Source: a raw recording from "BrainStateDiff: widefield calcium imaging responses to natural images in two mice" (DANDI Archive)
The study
Two three-month-old mice viewed 78 natural images, 80 trials of each, during widefield calcium imaging. The 12,480 preprocessed clips were released for modelling single-trial responses together with the ongoing activity before each image.

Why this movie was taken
It is a random sample of that collection, not chosen for what it shows. It shows mouse1 (male). Brightness is population calcium signal relative to each trial's pre-image baseline: brighter is more, darker less; no single cells are visible. Brain area, indicator and spatial scale are not stated. Left: a single trial. Right: the mean of 31 other trials of the same image, same field. Both use one linear scale, -0.039 (black) to +0.103 (white), so zero is a fairly dark grey. Frames are 0.024 s apart. Six trials of 28 frames (20 before the image, 8 from its onset) are joined, not in recording order; the clock is real only within a trial. Cuts: 0.67, 1.34, 2.02, 2.69 and 3.36 s; jumps there are not biology. Images (numbers 76, 53, 50, 55, 31, 40) appear at 0.48, 1.15, 1.82, 2.50, 3.17 and 3.84 s. Frames are trimmed and enlarged from 92 to 300 px, perhaps rotated or mirrored; no motion or bleaching correction was added.

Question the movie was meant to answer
How does the calcium signal behave before and after image onset, where, and how does a single trial compare with the mean of others?

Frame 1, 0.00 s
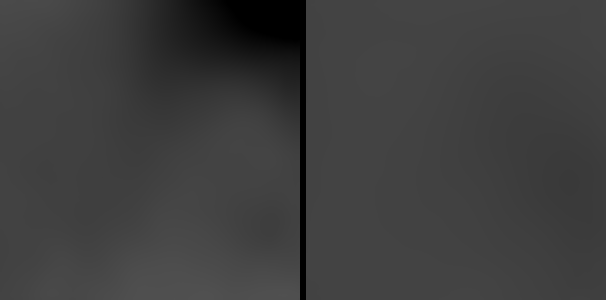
The field is a patch of living mouse brain surface, probably cortex, in which a calcium indicator reports the pooled activity of many neurons. When neurons fire, calcium enters through voltage-gated channels and the indicator brightens. Each point blends cell bodies, dendrites and axons through scattering tissue, so only population activity is visible. In mouse visual cortex, image signals arriving from the retina through the thalamus recruit local excitatory and inhibitory circuits within roughly 50-100 ms, on top of activity driven by arousal, movement and internal dynamics. The experiment asks how that ongoing state combines with the response to each image.

The tissue is now in ongoing activity, about half a second before image 76. In the single trial, most of the population sits near its baseline, but one corner lies far below it, at or under the floor of the scale. Because the reference is this trial's own pre-image period, that area was probably more active at other moments before the image; blood-volume change or movement could also darken it. The mean of 31 other trials is almost flat, with only a faint dip along one side, as expected if spontaneous fluctuations are not locked to the image and cancel on averaging.

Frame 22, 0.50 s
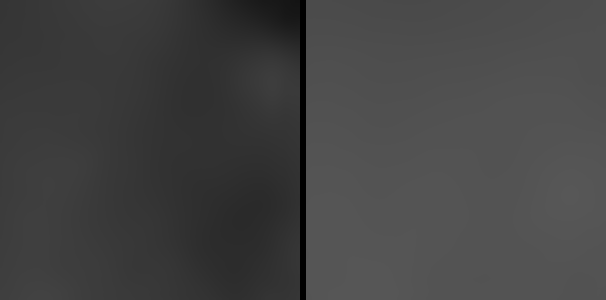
The tissue is still in ongoing activity: at 0.50 s image 76 has been on for only about 0.02 s, too short for retinal signals to reach cortex and raise calcium. In the single trial, most of the population sits modestly above baseline from about 0.14 to 0.24 s, ending highest toward the side below the unstable corner. It falls below baseline over 0.26-0.34 s, returns close to it near 0.41 s, and is low again from 0.43 s to onset. This could be a spontaneous alternation between more and less active network states, though blood flow may contribute.

The corner climbs from the floor to well above baseline in about 0.07 s, stays high until about 0.19 s, is back near the floor by 0.29 s, recovers briefly near 0.41 s and drops again. Fast indicators could follow such swings but slow ones could not, and the indicator is not stated, so motion, pulsation or noise are as plausible as firing.

The 31-trial mean instead climbs slightly, starting before onset on the side that was faintly low. That rise cannot be evoked by this image; it may reflect anticipation, the tail of a previous response or incomplete averaging. The single trial therefore enters the image below baseline, while the mean enters slightly above.

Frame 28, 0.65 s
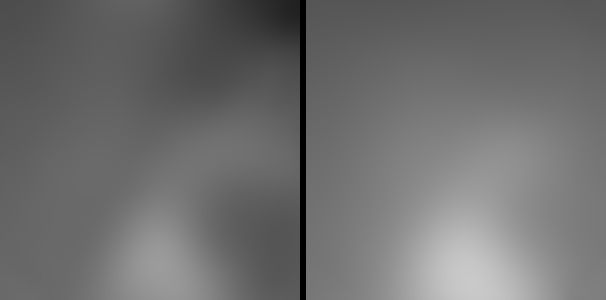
The cortex is now responding to image 76. A focal population begins to brighten at 0.53 s, about 0.05 s after onset, in both the single trial and the mean, peaks near 0.60 s and by 0.65 s is declining, clearly in the single trial and only slightly in the mean. Its latency and repeatable position fit thalamic input driving local neurons, perhaps in primary visual cortex. The early decline may reflect adaptation and recruited inhibition, though indicator kinetics and preprocessing also shape it.

Surrounding tissue rises more weakly. From about 0.60 s a fainter arm extends from the focus, clearest in the single trial and a shoulder in the mean. This could be spread through horizontal connections or delayed recruitment of a higher visual area.

The single trial peaks lower but started lower, so its increment is roughly similar to the mean's: the response seems to add to the ongoing state, although it fades sooner. The unstable corner stays below baseline while neighbouring cortex responds.

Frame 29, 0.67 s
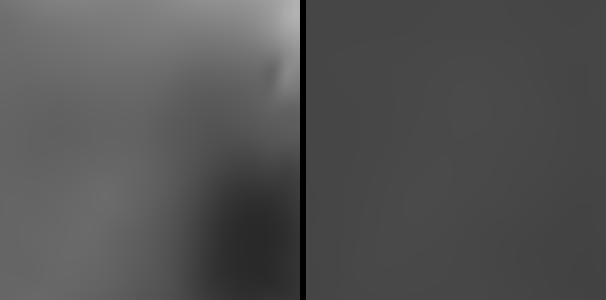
The cortex is now in a different trial, in ongoing activity about 0.48 s before image 53, so the vanished response is the cut and not a neural decay. In this trial much of the population sits modestly above its own pre-image baseline, while a broad area beside the site that responded to image 76 lies clearly below it. Neighbouring populations are thus moving in opposite directions, which could reflect local differences in network state, although blood volume can also darken tissue.

The mean of 31 other trials of image 53 is nearly flat around zero, so this pattern is not locked to the coming image and largely cancels on averaging.

The corner that was very low at the start of the first trial is now high. Its instability therefore recurs across trials, and a small, sharp dark notch beside it is finer than the surrounding smooth signal. A vessel, tissue edge or motion there looks more likely than neural activity, but one frame cannot settle it.

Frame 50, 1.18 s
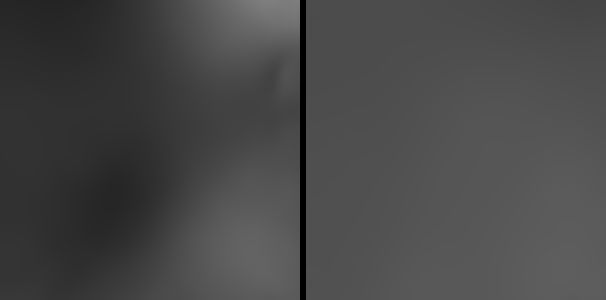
The cortex is still in ongoing activity: image 53 has been on for only about 0.03 s, too short for a clear evoked response. In the single trial, a broad low next to the response site deepens at 0.72 s, and then the population at the response site itself brightens from 0.79 s with no image present. It peaks near 0.82 s at about three-quarters of the single-trial response to image 76 and is back near baseline by 0.91 s, so this site can fire as a unit without visual drive. By 0.98 s it lies below baseline, while the formerly low area has risen modestly above it. This reversal, largely maintained to 1.18 s, could follow a local burst through recruited inhibition or a shift in network state, with blood flow or motion not excluded. The mean shows no such burst, so it is not locked to the image.

The mean does rise slightly by 1.10 s, before onset, most toward that formerly low side rather than at the response site. Recurrence before a second image makes chance less likely; anticipation or the presentation rhythm could produce it.

The corner drops to the scale floor and rebounds, and the notch reappears in place, strengthening the vessel, edge or motion reading.

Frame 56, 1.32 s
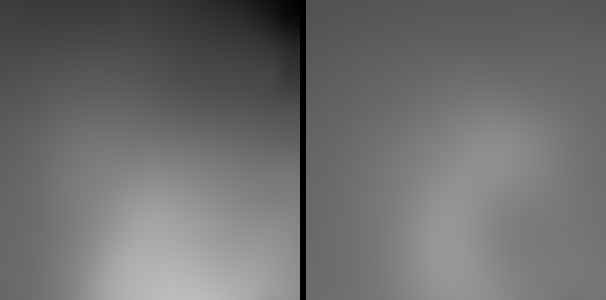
The cortex is now responding to image 53, and the same focal population leads as for image 76. In the mean it begins to brighten at 1.20 s, about 0.05 s after onset, peaks near 1.25-1.27 s and then declines. A curved arm emerges from it by 1.27 s and is nearly as bright as the fading focus by 1.32 s. This delay and persistence fit a first thalamically driven wave, probably followed by local or higher-area recruitment, although slower decay in the arm could contribute.

In the single trial, the focus starts from below baseline yet climbs to about the mean's peak, reaching it later, near 1.30 s. The flank that was already raised before onset climbs with it to well above the mean there, so the two merge into one broad, high response and no distinct arm stands out. The larger increment from a low start does not fit simple addition of a fixed starting level. Lower prior adaptation or changing excitability could explain it, but so could ongoing activity that recovers during the response and adds to it; in mouse visual cortex, ongoing fluctuations have been found to continue during visual responses and sum with them (PMC6510533).

The corner falls to the scale floor, but the mean does not, so this is not reliably image-locked.

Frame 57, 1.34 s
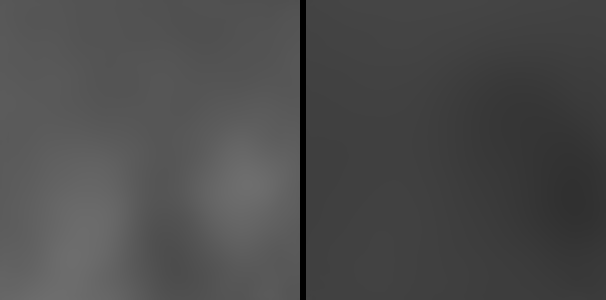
The cortex is now in a third trial, in ongoing activity about 0.48 s before image 50, so the evoked focus and arm vanish at the cut rather than decaying. In this trial nearly the whole population sits modestly above its own baseline. Two areas are most active, on either side of the site that led both earlier responses, with a trough near baseline between them. Separate local groups may be co-active in one network state, although blood volume could shape the pattern too.

The mean of 31 other trials lies slightly below baseline, lowest beyond the arm, close to where one of this trial's active areas sits, so that activity is not locked to the image. Because the reference is the pre-image average, an early dip and a later rise can be two ends of one slow drift. Recovery from the preceding image would give that shape, but so would a ramp of anticipation, so a low start alone cannot tell them apart.

The unstable corner is unremarkable here, so its swings are intermittent.

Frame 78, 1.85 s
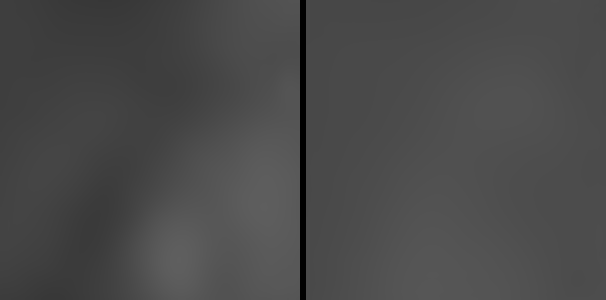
The cortex is still in ongoing activity: image 50 has been on for only about 0.03 s, less than the roughly 0.05 s the earlier responses took to appear. In the single trial, the active area beyond the focus drops well below baseline by 1.44 s, while its partner across the focus fades more gradually. Nearly the whole field is low by 1.58 s, then the first area rebounds by 1.68 s. Such a broad fall and patchy recovery could be a spontaneous swing in network excitability, with haemodynamics or motion still possible.

By 1.78 s, before onset, the population at the usual response site is weakly active, flanked by a depressed band, and it remains so at 1.85 s. As in the burst at 0.82 s, this site rises without image drive, though much less, so the coming response will start from a slightly raised local state.

The mean climbs from below to slightly above baseline by about 1.56 s, then levels off, and on the side where it had been lowest it slips back to about zero by 1.78 s. A rise that ends before onset fits recovery or a leftover fluctuation better than a steady build-up of anticipation.

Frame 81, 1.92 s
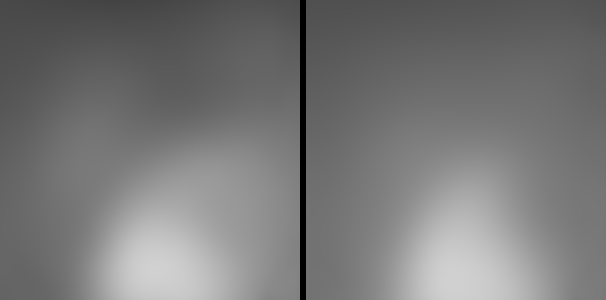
The cortex is now responding to image 50, and the same population leads for a third image, consistent with a fixed main entry zone for visual input. In both the single trial and the mean it begins to climb at 1.87 s, about 0.05 s after onset, and rises steeply to 1.92 s, with no inhibition-driven decline visible yet.

The single trial started slightly higher at this site but reaches about the same level as the mean, so its raised local state has not amplified the response so far. Its pattern differs more than its height: activity spreads as a broad shoulder into a neighbouring population that was already elevated before the response, while the mean stays a narrower cone. That population may have been more excitable, or ongoing activity may simply add to the evoked signal.

The depressed band beside the focus also moves above baseline, and surrounding tissue rises weakly in both, probably through wider recruitment plus scattered light.

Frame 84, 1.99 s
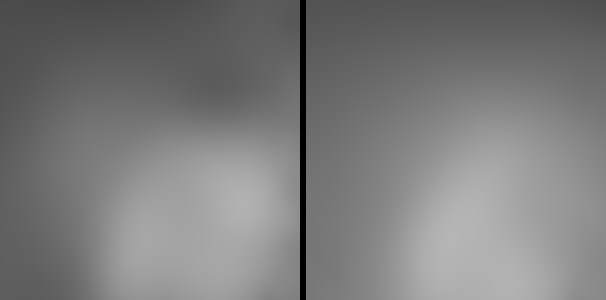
The response to image 50 passes its peak and shifts outward. The leading population peaks at about 1.92-1.94 s, roughly 0.1 s after onset, in both the single trial and the mean, then falls by 1.99 s.

While the focus fades, its neighbour in the single trial keeps rising and becomes the brightest site by 1.99 s, completing a curved arc. In the mean the arm and flanks also rise, though more diffusely, and level off by about 1.97 s. Because these populations gain signal as the focus loses it, slower decay alone cannot explain the arm; later recruitment through horizontal connections or a higher visual area is more likely. The neighbour's raised state before the response may have favoured its strong recruitment.

Beyond the arc, a band in the single trial rises only weakly and then barely changes, ending at about half the level the same tissue reaches in the mean, perhaps reflecting local inhibition or a lower ongoing state at the start.

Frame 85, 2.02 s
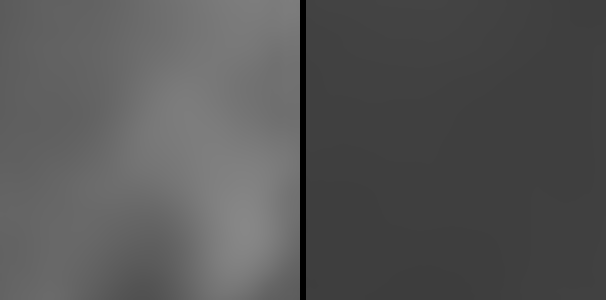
The cortex is now in a fourth trial, in ongoing activity about 0.48 s before image 55, so the loss of the evoked arc is the cut and not a decay. In this trial nearly the whole population sits above its own pre-image baseline. The strongest activity lies beside the usual response site, close to the neighbour that ended the last trial brightest, while a patch at or near that site stays around baseline.

The third trial also opened with activity flanking a quieter response site. The surrounding populations may therefore be co-active without image drive, perhaps through shared horizontal or inter-area connections, though two trials are few and blood volume could contribute. In other work, spontaneous cortical activity often resembles parts of evoked maps.

The mean of 31 other trials is slightly and almost evenly below baseline, so this raised, patchy state is not locked to the image. A low start again would suit slow drift or recovery if the mean climbs before onset.

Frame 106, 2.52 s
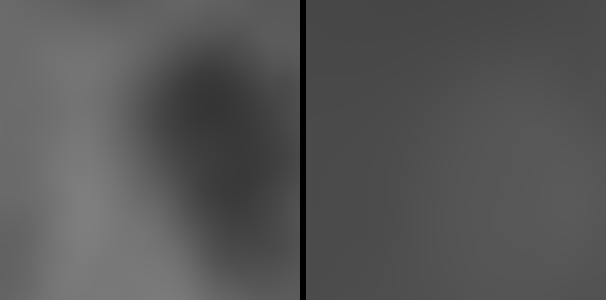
The cortex is still in ongoing activity: image 55 has been on for only about 0.02 s. In the single trial, the population declines across the field over roughly 0.3 s, with a brief pause near 2.23 s, and one side comes close to the scale floor at 2.35 s. That side then recovers faster than it fell: it is above baseline by 2.42 s and peaks near 2.47 s. By 2.50 s the activity has moved across the field to the far side, while the neighbour that was most active at 2.02 s has fallen back to about baseline by 2.52 s, joining an elongated area that stays slightly below it. This resembles a quiet network state followed by renewed firing that sweeps from one population to the next, perhaps through horizontal connections, though blood flow or motion could contribute.

The mean climbs from slightly below to slightly above baseline, as slow drift predicted. But one side dips around 2.26 s before becoming the highest, so a smooth recovery is not the whole explanation; anticipation or incomplete averaging remain possible. The image will arrive on a patchy, rapidly changing state in this trial, but a nearly uniform one in the mean.

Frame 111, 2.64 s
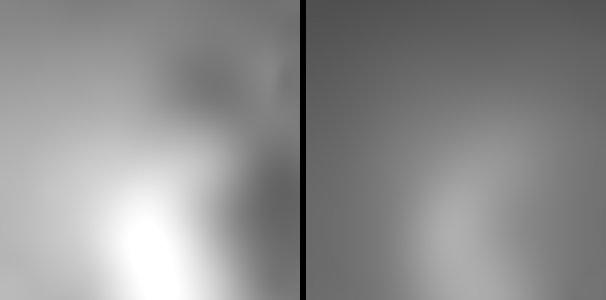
The cortex is now responding to image 55, and the usual population leads for a fourth image. In the mean it begins to rise faintly at 2.54 s, is clear by 2.57 s and levels off by about 2.62-2.64 s, as a curved arm extends from it. This repeats the sequence of focal drive followed by wider recruitment.

In the single trial, the focus starts moderately higher, although its spontaneous activity had been receding just before, and it climbs much further, reaching the scale ceiling by 2.64 s, so its true peak is hidden. Tissue on the far side, where the spontaneous upswing had just arrived, rises about twice as much as in the mean. That upswing therefore probably continues there and adds to visual drive; higher excitability could also amplify the response, but these frames cannot separate the two.

The previously low neighbour remains the darkest tissue, with a strong, short arm reaching between its two darkest parts. Yet it too climbs, by about as much as the mean at the field edge and about twice as much nearer the arm. Its low level thus reflects mainly its low start, which fits ongoing activity adding to the response and gives no sign that local inhibition blocks recruitment.

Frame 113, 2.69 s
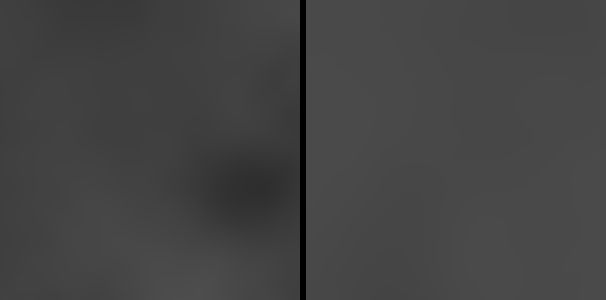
The response to image 55 has begun to decline in its leading population before the cut. By 2.66 s the single trial's focus has dropped just below the scale ceiling, so its hidden peak came by about 2.64 s; the mean's focus dims too. In both, the arm roughly holds as the focus fades, again fitting later recruitment. The low neighbour beside it stops climbing: its edge is still lower than in the mean, but its part near the arm has passed the mean, so it was recruited despite its low start.

At 2.69 s the cortex is in a fifth trial, about 0.48 s before image 31. Most of the population sits close to its own baseline, apart from a modestly depressed patch beside the usual response site, perhaps a local lull in firing or a blood-volume effect. The flanking activity that opened the third and fourth trials is absent, so that pattern is not a regular starting state.

The mean is flat near zero rather than low, as it was before image 53, so a low opening is not consistent across images.

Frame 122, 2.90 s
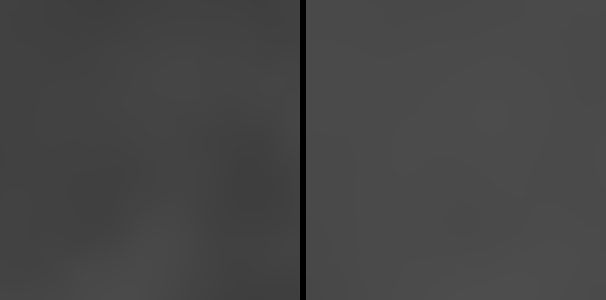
The cortex in this single trial passes through a brief, broad lull and returns to a quiet state, with image 31 still about 0.27 s away. The patch beside the usual response site deepens to about two-thirds of the way to the scale floor by 2.74-2.76 s, and much of the surrounding population falls with it. Most tissue has rebounded by 2.78 s, a strip alongside the patch among the first; the patch lags, nearing baseline by 2.88 s. A short network-wide pause in firing, deepest where activity was already low, would fit. Slow haemodynamics are too sluggish for this, which weakens my blood-volume suggestion, but heartbeat pulsation (about 0.1 s per beat in mice) or motion remains possible.

The mean makes a much shallower dip from about 2.74 to 2.83 s, then returns to or just above zero. Its quick end argues against a purely slow recovery, and a dip this small could simply be fluctuation that 31 trials do not fully cancel.

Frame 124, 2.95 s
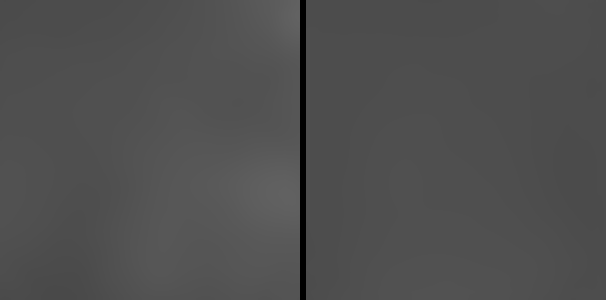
The cortex in this single trial swings from slightly below baseline to modestly above it across nearly the whole field in about 0.05 s, with image 31 still roughly 0.2 s away. A broad upswing in spontaneous firing, perhaps rebound excitability after the lull, would fit. It is small, on average about a tenth of a typical evoked peak.

The rise is uneven: by 2.93 s a central band and one margin of the field lead, and by 2.95 s the strongest activity inside the field lies in and beside the patch that was lowest during the lull. That population has reversed its relative state without image drive, while tissue on the opposite side stays near baseline. A second rise at a corner touches the field edge, so motion or pulsation is harder to exclude there.

The mean of 31 other trials edges up only slightly and almost evenly, so this pattern is not locked to the image.

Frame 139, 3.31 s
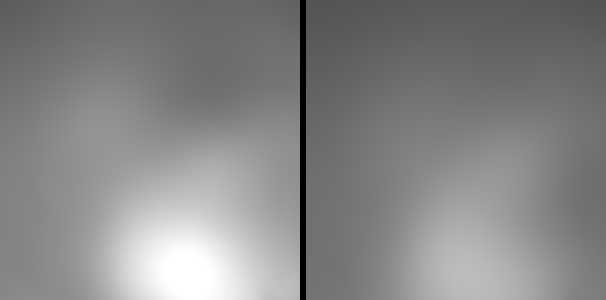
The cortex is now responding strongly to image 31, with the usual population leading for a fifth image. Before onset, the single trial's broad upswing subsides to near baseline by 3.07 s, leaving a local active patch that fades by about 3.12 s. A second modest upswing then lifts nearly the whole field at 3.17-3.19 s, too soon to be evoked, so the response site starts slightly above baseline and above the mean, though below its most active neighbours.

The site begins to climb at 3.22 s in both views and by 3.26 s is the brightest, higher in the single trial. By 3.31 s the mean's focus has dimmed slightly as its arm extends, whereas the single trial's focus has reached the scale ceiling, hiding its true height. Its lead over the mean by then is several times its lead at the start, so the small starting offset alone cannot account for it; lower adaptation, greater excitability or ongoing activity still rising during the response could.

A separate population across the field also rises, more in the single trial, leaving a weaker zone between it and the arm. This fits recruitment of another visual area, though scattered light probably lifts the background.

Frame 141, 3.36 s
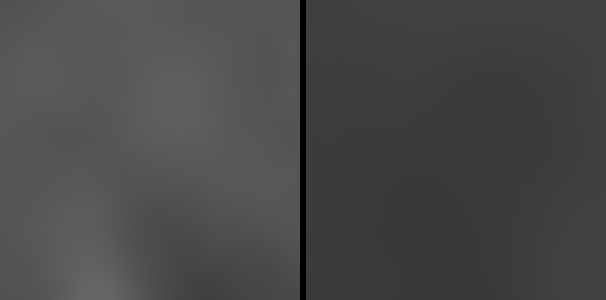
The response to image 31 persists in the single trial to the end of its record: at 3.34 s, about 0.17 s after onset, the focus is still at the scale ceiling while the arm strengthens slightly. The mean's focus is already fading as its arm holds. The trial's response is thus longer as well as larger, perhaps because inhibition or adaptation curbs it later, or because spontaneous firing adds to it.

At 3.36 s the cortex is in a sixth trial, about 0.48 s before image 40. Most of the population sits modestly above its own baseline, but the usual response site stays near it, with a small active patch alongside. Flanks more active than the response site now open three of six trials, so this state recurs without being the rule.

The mean is slightly below baseline, faintly lowest around the response site and arm. If real, that could be lingering suppression after the preceding image, or a slow drift strongest in visually driven tissue.

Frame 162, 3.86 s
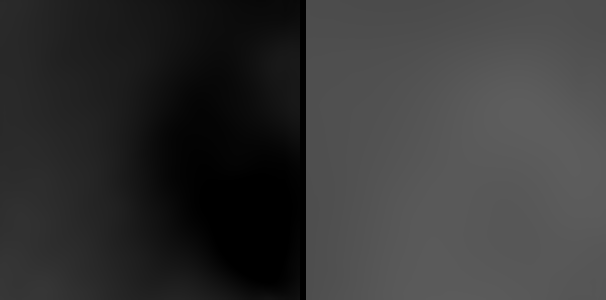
The cortex in this single trial goes from a modestly active state into the deepest, broadest pre-image low so far, and image 40, on for only about 0.02 s, cannot be the cause. The population sinks toward baseline by 3.53 s, then neurons beside the usual response site, on the arm's side, rise together at 3.60 s while the site itself stays near baseline. That burst is gone by 3.70 s, and the same tissue falls furthest, touching the scale floor at 3.77 s. It eases partly at 3.82 s and drops to the floor again by 3.86 s, while the response site is clearly low but less so. Synchronous firing followed by a network-wide silent period, through inhibition or withdrawn excitation, would fit, though motion or blood flow remains possible. The image will therefore arrive on a strongly depressed state.

The mean climbs from slightly below baseline to zero by about 3.50 s, stays there until about 3.70 s, then rises modestly by 3.79 s and holds flat to onset, slightly highest along the arm. A late step fits anticipation better than a single slow drift, and its flat end, away from the site that leads responses, is not what backward filter smear should give. The single trial moves the opposite way, so its low is not locked to the image.

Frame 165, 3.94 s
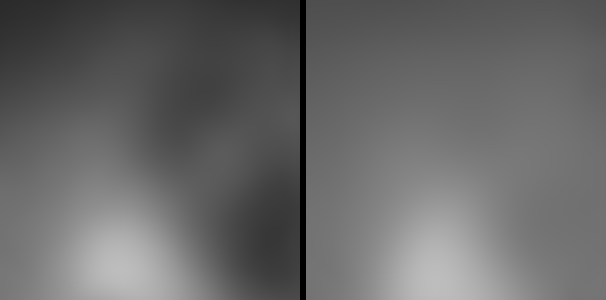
The cortex is now responding to image 40, with the usual entry zone leading for a sixth image despite the deep pre-image low. In the mean its centre is shifted by about a tenth of the field width from that for image 31, away from the arm, perhaps because image layout falls differently on a map of visual space. It begins to climb at 3.89 s, about 0.05 s after onset, in both views. In the single trial the focus starts well below baseline and is still rising at 3.94 s, when it has reached about the mean's level, so its increment is clearly larger. As with image 53, this does not fit simple addition of a fixed starting level: less adapted synapses or intrinsic rebound could boost the response, though spontaneous recovery may coincide with it and add.

The deepest low lies beside the response site, on the arm's side. That tissue leaves the scale floor between 3.89 and 3.94 s, when a faint arm separates two areas at or slightly below baseline. Visual recruitment and network rebound could both lift it. The far corner remains low, while the mean rises modestly almost everywhere.

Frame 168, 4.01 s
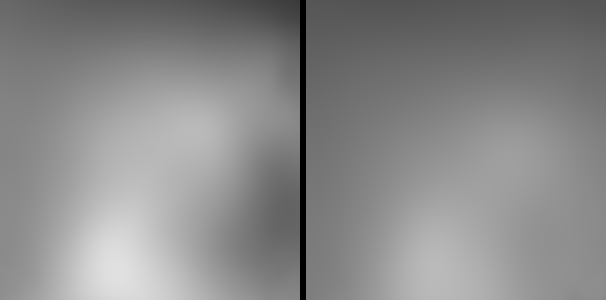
The cortex in this single trial swings from a depressed state to a response larger than the mean's. The focus passes the mean by 3.96 s and peaks near 3.98 s, about 0.14 s after onset; the mean's peaks near 3.96 s. Both foci then dim while their arms hold or strengthen slightly, so in the mean, later recruitment follows focal drive for the sixth time.

One low area beside the arm not only recovers but joins the arm's brightest part by 4.01 s, so a low start did not prevent recruitment, much as for the part of the low neighbour nearest the arm with image 55. The other stays weakest but also rises above baseline. The far corner climbs steeply too, where the mean barely changes. That favours a network-wide rebound coinciding with visual drive, perhaps with enhanced excitability, though motion or blood flow could add to so broad a change.

Across these six trials, the entry zone is consistent and the focus-to-arm sequence holds in every mean, while the single trials differ in size, duration and spread; starting level alone does not predict them.

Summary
Light entering the eye is relayed from retina through thalamus to cortex, where firing neurons admit calcium and brighten the indicator; the pooled signal here suggests visual cortex. Before images, single trials fluctuate: a burst at the response site itself at 0.82 s, widespread lows near 1.58, 2.35 and 3.86 s, and an upswing that crosses the field at 2.42-2.52 s. These patterns are largely absent from the means, so they are not image-locked.

About 0.05 s after each image, the same entry zone begins to respond (about 0.53, 1.20, 1.87, 2.54, 3.22 and 3.89 s), its centre shifting by up to about a tenth of the field between images. The mean's focus peaks about 0.12 s after onset, then fades as a curved arm holds or strengthens; the arm reaches half its height roughly 0.02-0.04 s after the focus. This probably reflects thalamic drive followed by local or higher-area recruitment.

Single trials vary around that sequence: no distinct arm stands out for image 53, it is short but strong for image 55, and image 31's focus shows no decline before its record ends. Ongoing state, inhibition and adaptation could each contribute.

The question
Partly answered. Before onset, the mean stays near baseline with small drifts (0.00, 1.34, 3.79 s), while single trials fluctuate widely and patchily. After onset, the mean always responds most strongly in one zone; its later arm is clear at 1.32 and 4.01 s. Single trials differ in height, duration and spread: image 53's focus is late and broad, image 55's and 31's reach the scale ceiling, and image 40's recovers from a deep low to exceed the mean. Six trials, one per image, cannot show whether prior state causes these differences. Records end about 0.17 s after onset, so full decay is unseen, and motion and blood flow remain possible. The sharp notch near the unstable corner recurs at the same place in other recordings of this mouse, so it is a fixed structure, probably a vessel or edge.

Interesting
1. The arm holds or strengthens while the focus fades (1.99, 2.66, 4.01 s). This could be sequential recruitment of a higher visual area. I am fairly confident of the order in the means, but not of the route. Retinotopic mapping, with silencing of the focus, would test it.

2. Responses to images 53 and 40 begin below baseline yet reach or exceed the mean, whereas image 76's began low and peaked low and image 55's began high and peaked high. Over 18 trials of this mouse in three recordings, about half of a starting offset from the mean carried through to the peak, with wide scatter. Ongoing activity that keeps changing and adds to the response would fit, as reported in mouse visual cortex (PMC6510533); reduced adaptation or rebound may also act. Confidence is low. Relating response to prior state across all trials, with matched no-image periods, and recording arousal would test it.

3. The mean is slightly raised at onset before four images (76, 53, 55 and 40) but hardly before 50 and 31. This could be anticipation or recovery from the preceding image. Backward filter smear is less likely, because the rise is usually highest away from the focus and is not seen in comparable 31-trial means from the other mouse, whose responses are as large. I am moderately confident of the rise, not its cause. Randomised intervals, omitted images and unfiltered data would separate these.

